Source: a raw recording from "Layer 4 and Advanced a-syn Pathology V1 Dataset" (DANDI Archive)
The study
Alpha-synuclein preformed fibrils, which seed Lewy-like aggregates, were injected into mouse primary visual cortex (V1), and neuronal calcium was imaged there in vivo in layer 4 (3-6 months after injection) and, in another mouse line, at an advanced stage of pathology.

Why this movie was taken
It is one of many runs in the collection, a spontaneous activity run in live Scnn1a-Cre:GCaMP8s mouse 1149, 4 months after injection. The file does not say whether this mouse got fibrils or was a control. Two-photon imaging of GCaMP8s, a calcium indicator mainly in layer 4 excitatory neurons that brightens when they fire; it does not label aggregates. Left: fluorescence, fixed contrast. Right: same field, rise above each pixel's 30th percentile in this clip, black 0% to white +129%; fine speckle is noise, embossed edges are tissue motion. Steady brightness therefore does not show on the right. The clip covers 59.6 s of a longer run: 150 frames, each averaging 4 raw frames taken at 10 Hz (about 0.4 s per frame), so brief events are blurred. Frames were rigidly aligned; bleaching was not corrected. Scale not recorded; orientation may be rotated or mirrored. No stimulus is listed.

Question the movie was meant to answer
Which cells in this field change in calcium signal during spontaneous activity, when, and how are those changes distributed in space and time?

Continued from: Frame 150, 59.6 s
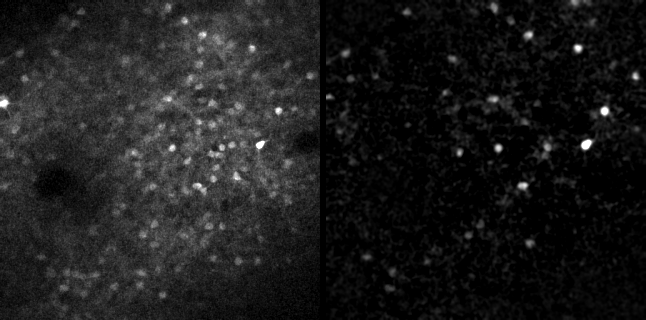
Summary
Layer 4 excitatory neurons receive thalamic input and excite one another under local inhibition. Spikes admit calcium, GCaMP8s brightens, and pumps and exchangers then clear it. Over the minute, small and changing sets of neurons fired in bursts or trains. At 0.0 s a few separated cells were active. From 8.8 to 10.4 s a neuron on the smaller-vessel side fired strongly, then decayed over about 4 s; it fired again at 26.8, 30.0 and 34.4 to 43 s. By 23.2 s a central neuron reached the display limit, and the far flanking neuron's long train ended by 28.4 s. Broader recruitment near 30.0 s and 33.2 s soon split into separate trajectories. A central group formed from 41.2 to 42.8 s, then gave way to one dominant burst neuron from 44.4 to 48.0 s. By 54.8 s three far-side neurons dominated, and they were still active at 59.6 s as scattered cells joined. Haze rose and fell by 10 to 20%, about every 7 s, in step across the field; it probably comes largely from neurites.

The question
The movie answers this partly. About 60 somata rise strongly (above 60%) at some time, but typically only about five at once. The strong set changes between 0.0, 23.6, 32.0, 44.8 and 59.6 s, with some members returning: two of the four strong at 23.6 s are strong again at 32.0 s. Events last from under a second to many seconds, are staggered, and are scattered through the labelled tissue with no travelling wave seen at 0.4 s. Neighbours often diverge (10.4 to 17.6 s, 24.4 s), while loose co-recruitment appears at 30.0 and 33.2 s; the central cells of 41.6 to 42.0 s start one after the other. Averaging to 0.4 s hides spike order, the percentile baseline hides steadily active cells, and haze and focus changes blur weak signals. Treatment is unknown, so no link to alpha-synuclein can be drawn.

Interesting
1. Two far-side neurons glow brightly with little rise until about 45 s, then dim smoothly to about 30% of that level by 59.6 s. The somata around them stay sharp, so a focus tilt is unlikely; I am moderately confident that they left a tonically high calcium state. A calcium-insensitive red marker would test this, and targeted recording would show whether they fired tonically.

2. Thin processes brighten with somata and fade first (8.4 to 10.4 s, 45.2 to 45.6 s), and two reappear with the same cell (17.6 to 19.6 s; 38.0, 40.4 to 41.2 and 48.4 s). Faster clearance in thin neurites is likely, and I am moderately sure the repeated pairs belong together. Sparse labelling with fast line scans would test this.

3. The field-wide haze recurs with eight troughs 6.4 to 8.0 s apart. Quiet somata hardly change above their surroundings as it swings, which favours added neurite or out-of-focus light over whole-field dimming, but the vessel lumen brightens with it, so its depth is unknown. In other V1 recordings neuropil is coherent over at least 200 µm (PMC5519560), and blood-vessel changes can also alter two-photon signals (PMC12119086). One minute cannot establish a rhythm; pupil, running and an inert fluorophore over the full run would test arousal and blood-flow causes.

4. Adjacent neurons often burst in turn or diverge. This could reflect local inhibition, distinct thalamic inputs or chance; I am confident of the divergence, not of its cause. Shuffled-timing statistics would test chance, and interneuron silencing would test inhibition.

